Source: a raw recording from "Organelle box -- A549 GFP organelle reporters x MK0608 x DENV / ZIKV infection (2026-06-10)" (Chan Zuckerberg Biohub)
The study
Live A549 human lung adenocarcinoma cells carry one GFP organelle marker and one mCherry virus reporter. Wells are uninfected or infected with dengue or Zika virus, with MK-0608 (an inhibitor of viral genome replication) or its solvent DMSO. They are imaged in 3D every 6 h on a spinning-disk confocal.

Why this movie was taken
It is one field of many, not chosen for what it shows. Well D5 received Zika virus and 30 µM MK-0608; uninfected and DMSO wells are the comparisons. Top left: GFP-TOMM20, mitochondrial outer membrane (maximum projection, perhaps not the cells' whole depth). Top right: label-free phase, one plane. Bottom left: mCherry pAL17, a Zika translocation sensor; from general knowledge, such sensors are anchored in the endoplasmic reticulum and enter the nucleus once cut by viral protease. Bottom right: merge, GFP green, mCherry magenta. Four frames, at 0, 6, 12 and 18 h after the first; filming began a few hours after virus was added, dose not given. 0.352 µm per pixel. Gamma 0.7, bright parts can saturate; no bleaching, drift or focus correction. Cells can move, divide or detach unseen between frames.

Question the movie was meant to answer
With virus and MK-0608 both present, where is the sensor signal, and how do mitochondria and cells look over 18 h?

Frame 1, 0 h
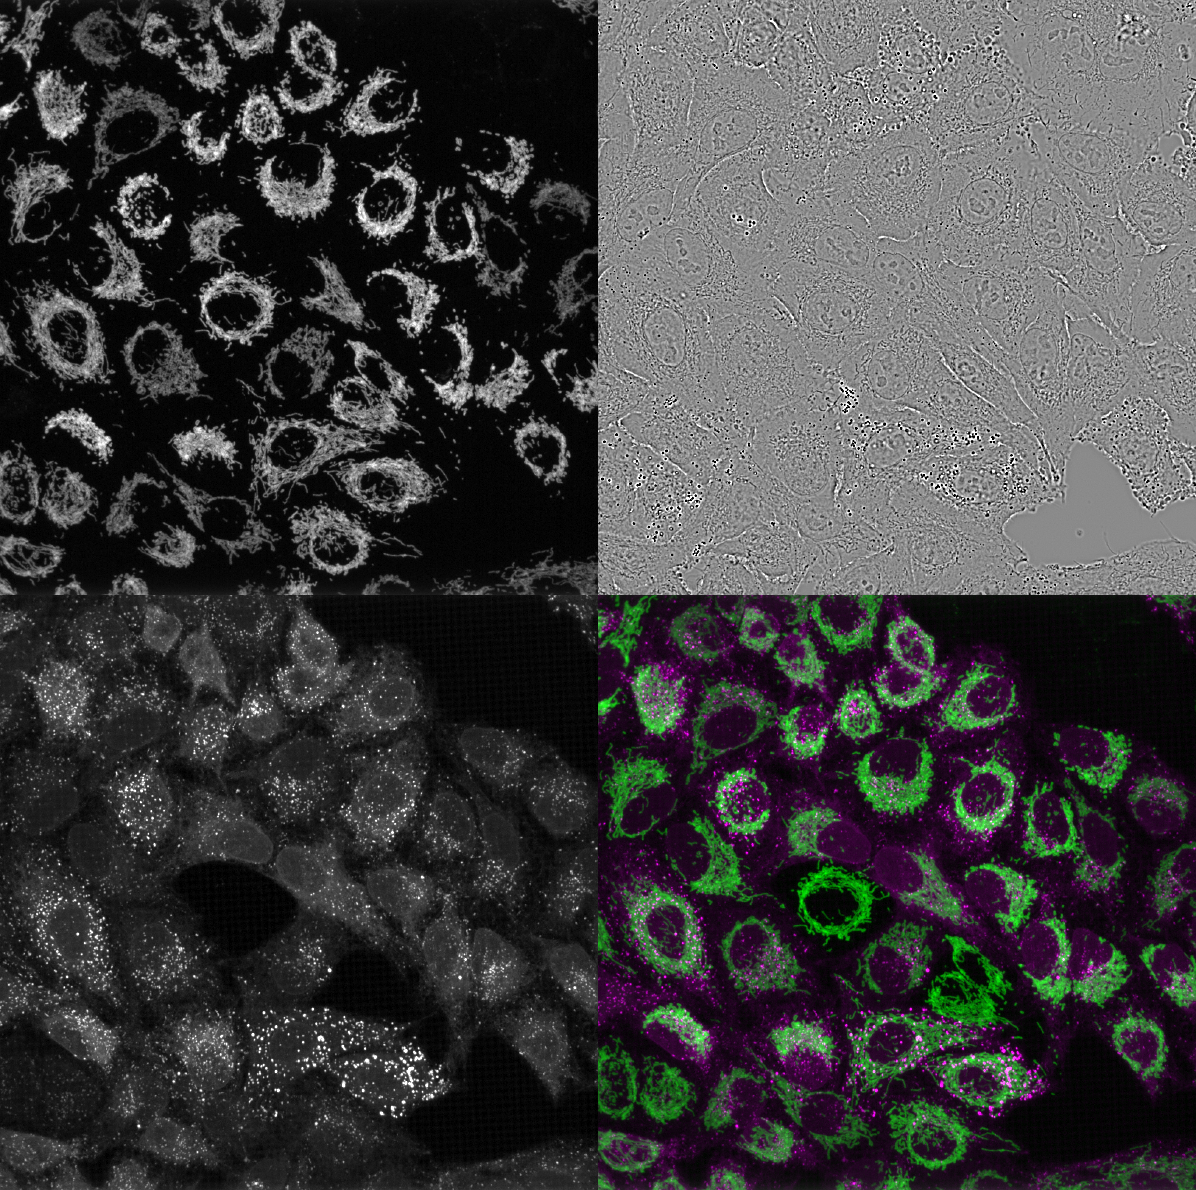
These A549 lung epithelial cells carry two reporters: TOMM20 marks the mitochondrial outer membrane, and the pAL17 sensor probably sits on the endoplasmic reticulum (ER). Zika normally translates its genome at the ER, where its NS2B-NS3 protease cuts the viral polyprotein and should also free the sensor to enter the nucleus. MK-0608, a nucleoside analogue, blocks genome copying by the viral polymerase. It does not directly block the protease, so incoming genomes could still yield a little of it. The test is whether nuclear sensor stays low and the cells stay healthy.

A few hours into exposure, the cells look largely intact. They form a nearly continuous, spread sheet with one bare gap, and phase shows clear nuclei with nucleoli. Mitochondria form perinuclear rings and one-sided crescents of mostly fine tubules, with shorter, denser pieces in some cells. The sensor is mainly a dim cytoplasmic haze plus bright puncta, with no strongly filled nuclei. A few nuclei are as bright as their cytoplasm or slightly brighter, perhaps baseline leakage or early cleavage. The puncta, brightest in two granule-rich cells by the gap, may be lysosomes or aggregates. Several cells with mitochondria lack visible sensor, so they cannot report infection.

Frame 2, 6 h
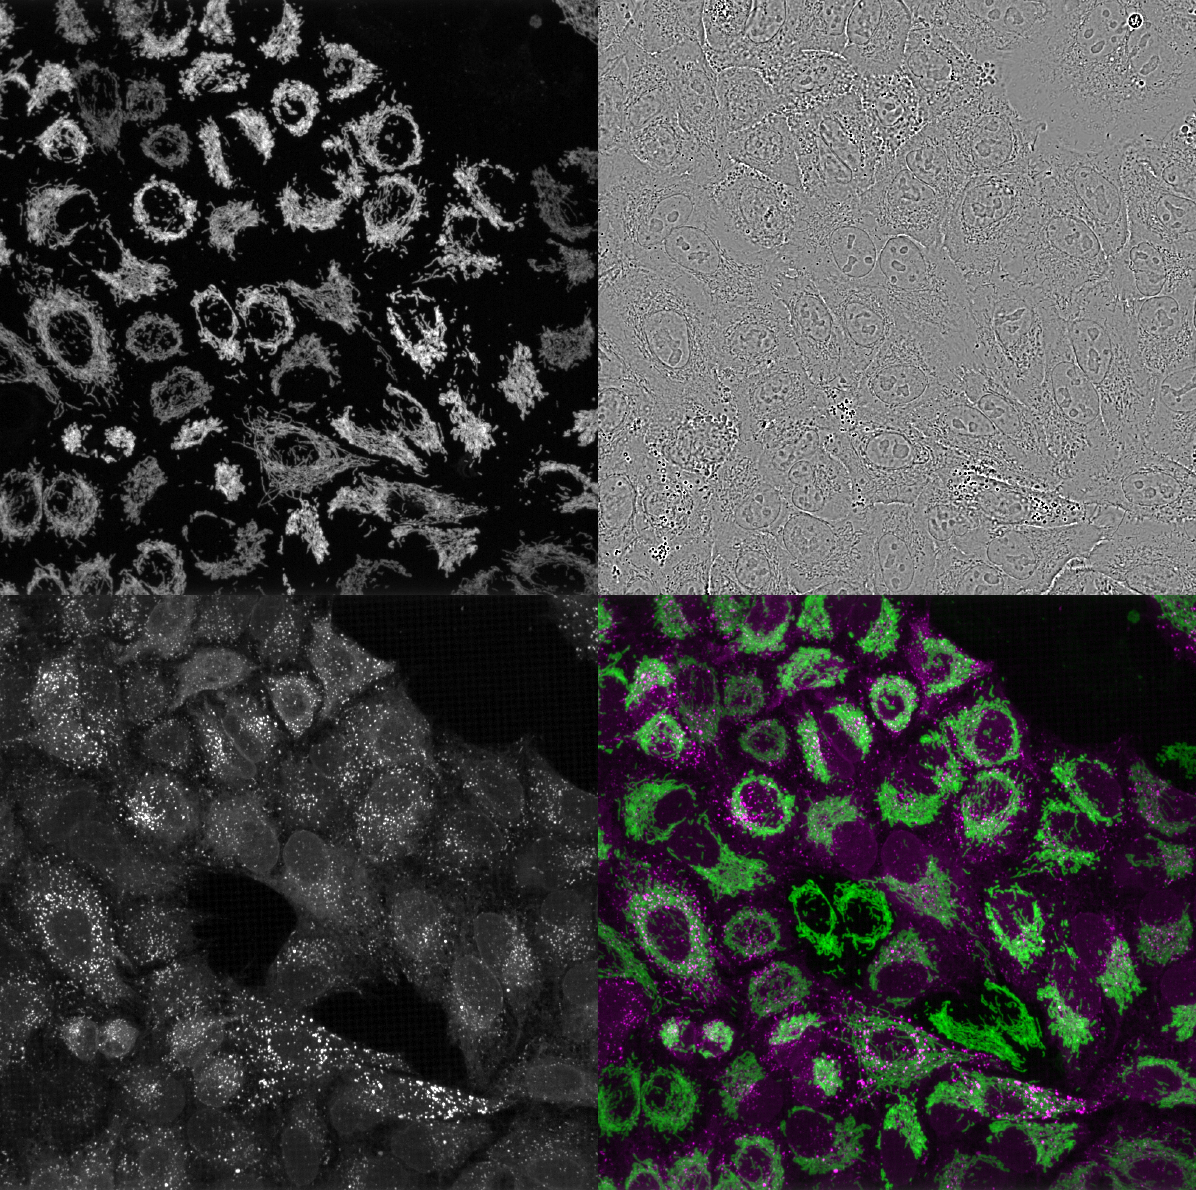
The cells keep dividing and moving, so virus plus 30 µM MK-0608 has not visibly stopped the sheet from growing. Where one sensor-negative cell had a single mitochondrial ring, two smaller adjoining rings now share the same sensor-dark patch, so it most likely divided between frames. Elsewhere, two small, rounded cells sit side by side with compact mitochondrial clumps, probably daughters finishing division. Cells fragment their mitochondria in mitosis to share them out, so those clumps need not mean viral damage. Most other cells keep tubular networks, some very long and fine. Cells have also spread over the bare gap, and one granule-rich cell beside it has stretched out.

The sensor remains mostly haze and puncta. A few nuclei, including a neighbouring pair, slightly exceed their cytoplasm, but none is strongly filled. That fits little protease activity, as expected if MK-0608 blocks replication, but sparse infection or too early a time would look the same without the DMSO wells.

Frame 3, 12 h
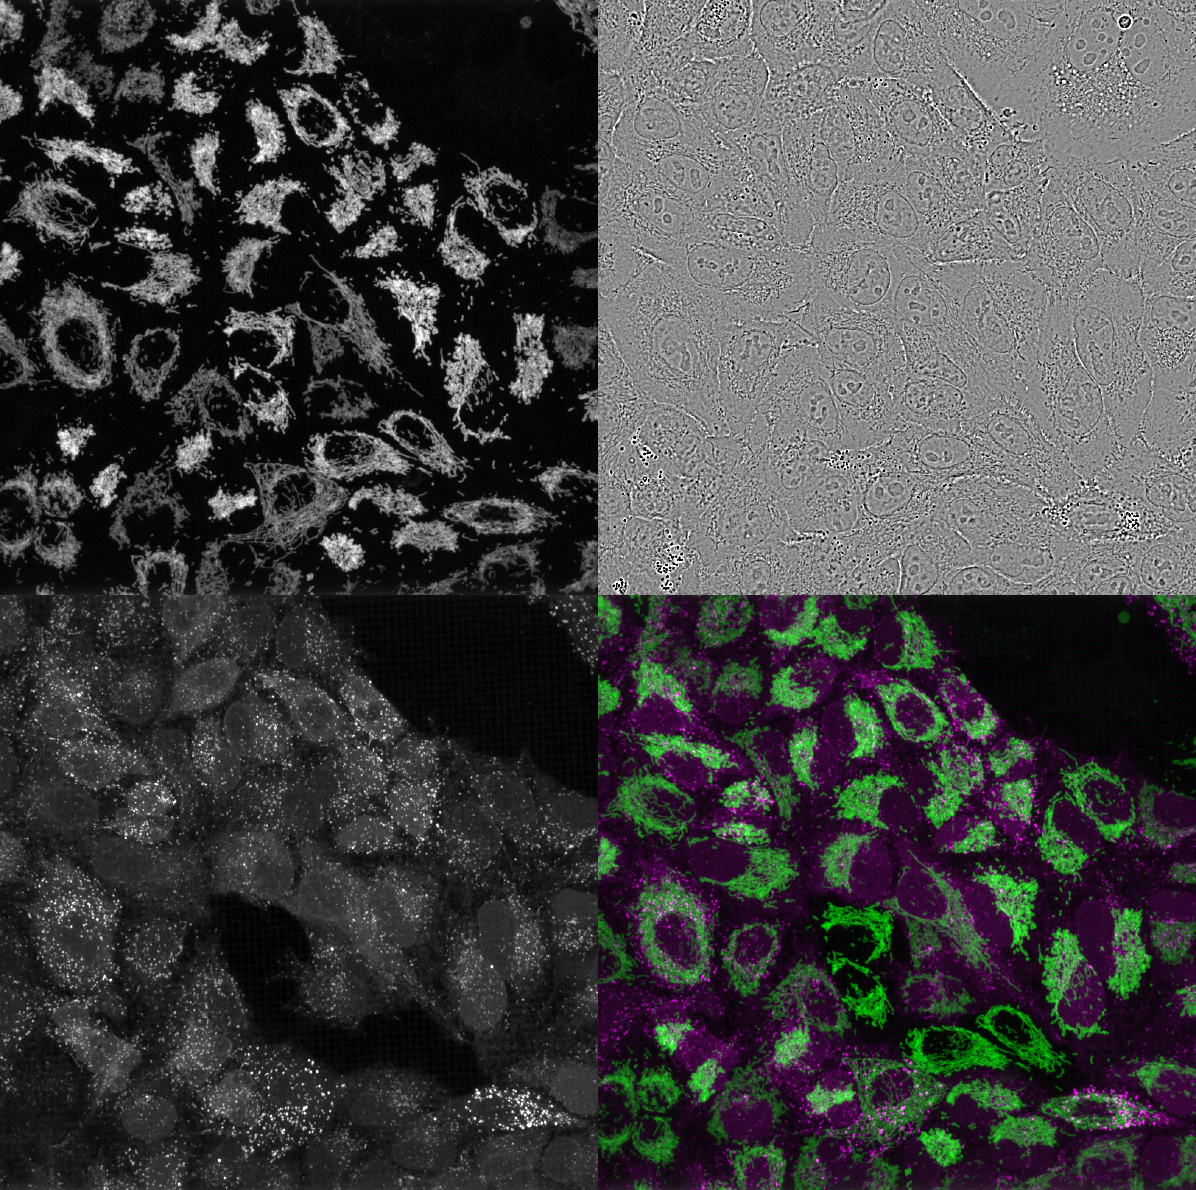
The sheet is still dividing and rearranging, which argues against strong toxicity from either virus or drug. One puncta-rich cell with a mitochondrial ring at 6 h has given way to two adjoining cells with short, clumped mitochondria, each holding bright sensor puncta. The likely explanation is a division that shared out both mitochondria and puncta. The earlier sensor-negative pair has swapped closed rings for open crescents, while another such pair has gone from one-sided strips to rings, so these shapes track cell shape and nuclear position rather than damage. Tubular networks persist in most cells.

The sensor is still haze and puncta. A few nuclei are evenly lit and sit slightly above their cytoplasm, by about 1.2 to 1.4 times, but none is strongly filled, so protease activity stays undetected or only hinted at. In two fields of the DMSO Zika well many nuclei are already filled by now, so the lag here fits MK-0608 holding the virus back, although these are single wells and local infection may differ.

Beside the sheet, a large, flat, reporter-negative cell with two nuclei has filled the cytoplasm next to them with round vesicles, which were few and small at 6 h. They could be lipid droplets or swollen endosomes or lysosomes, and nothing here identifies them.

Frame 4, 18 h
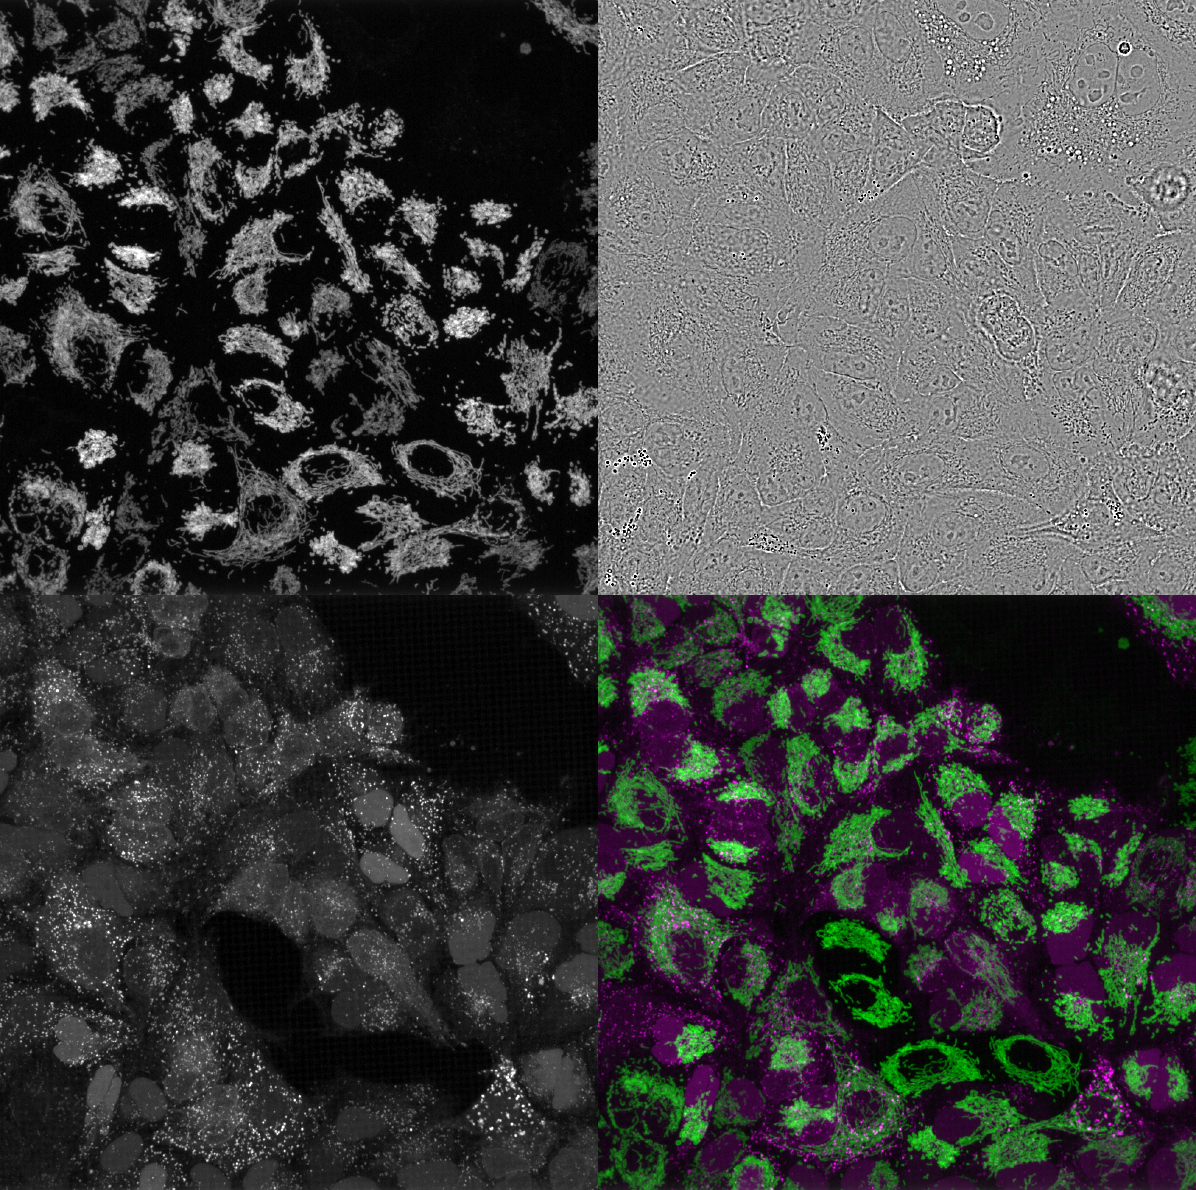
The sensor has now gathered in the nuclei of a minority of cells, at least a dozen, the first clear sign that viral protease is cutting it. The brightest are three neighbours near the flat cell, about three times brighter than the cytoplasm around them, whose diffuse haze has dimmed while their puncta stay outside. That is what release from the cytoplasm should look like, with the puncta a pool the protease does not free. Protease made despite MK-0608, from incoming genomes or incomplete block, could do this. Simple leakage or a drug effect is less likely, because uninfected wells with or without MK-0608 show no such set of filled nuclei at this time. DMSO Zika fields have about three times as many as this one, so the drug probably delays infection without abolishing it.

The likely daughters of the division caught at 6 h both have filled nuclei now but did not at 12 h, which argues against sensor simply trapped at mitosis and fits a shared infection. Several filled nuclei are notched or lobed, perhaps pressed by organelles or viral membranes beside them; Zika builds its replication compartment next to the nucleus (PMC13517270).

The three bright neighbours keep short-to-tubular mitochondria, so nuclear sensor comes without obvious mitochondrial collapse. Several cells have rounded up in phase; one holds short, scattered mitochondria, which fits mitosis but also early detachment. The flat cell remains full of vesicles, and another beside it has now gained them. Most other cells still look healthy.

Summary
These A549 cells test whether MK-0608 keeps Zika from making much protease. Zika translates its genome at the ER; its NS2B-NS3 protease should release the ER sensor into nuclei. MK-0608 targets genome copying, so incoming genomes could still yield some protease.

At 0 h the cells formed a spread sheet with mostly tubular mitochondria, and the sensor was cytoplasmic haze and puncta. By 6 h cells had covered the bare gap, and a sensor-negative cell had probably divided. By 12 h a puncta-rich cell had probably divided too; a few nuclei slightly exceeded their cytoplasm but none was strongly filled. At 18 h at least a dozen nuclei stood clearly above their cytoplasm, the brightest about threefold, and several cells had rounded, while most stayed spread. Mitochondria shifted between rings, crescents and compact clumps, with many networks still tubular, so there was no general mitochondrial collapse.

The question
The sensor is in cytoplasm and puncta in nearly all reporting cells at 0, 6 and 12 h, then clearly nuclear in a minority at 18 h. Mitochondria stay mostly short-to-tubular, including in the three brightest nuclear-positive cells, and look much like those of uninfected wells. The rounded cells at 18 h could be dividing, detaching or injured.

The comparison wells say more. By one measure, two DMSO Zika fields each had over 30 filled nuclei at 12 h and about 40 at 18 h, against 1 and 13 here and 1 and 20 in another field of this well. Uninfected fields, with or without the drug, showed no such rise. So the late nuclear signal most likely reports infection, and MK-0608 most likely delays and thins it without abolishing it. In Vero cells a few to 15 µM already halves replication of related viruses and Zika alike (PMC4862633), so some escape at 30 µM would not be surprising. With one well per condition, this could still reflect uneven infection; more wells and viral RNA staining are needed. The DMSO Zika fields also hold more dotted, scattered mitochondria.

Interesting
1. Nuclear-positive cells partly cluster at 18 h. The likely daughters of the 6 h division both turned positive between 12 and 18 h, and two of the three bright neighbours probably come from one cell that divided between 6 and 12 h. Shared infection explains this best, but local spread is possible. Tracking every 10–15 min, then staining for NS3 and double-stranded RNA, would separate these; a cleavage-resistant sensor would test leakage.

2. The flat, binucleate cell gains many vesicles beside its nuclei between 6 and 12 h and keeps them at 18 h; a neighbouring flat cell follows by 18 h. They could be lipid droplets, swollen endosomes or lysosomes, from stress, drug or virus. The gain is fairly certain, its identity is not. Lipid and LAMP1 staining across control wells would help.

3. Sensor puncta are very uneven between cells, probably pass to daughters at division, and stay outside when the haze moves into nuclei. They also occur in uninfected wells, so infection does not make them. They may be lysosomal mCherry, which resists degradation, or aggregates. LysoTracker and lineage tracking would test both, and whether puncta load affects nuclear reporting.

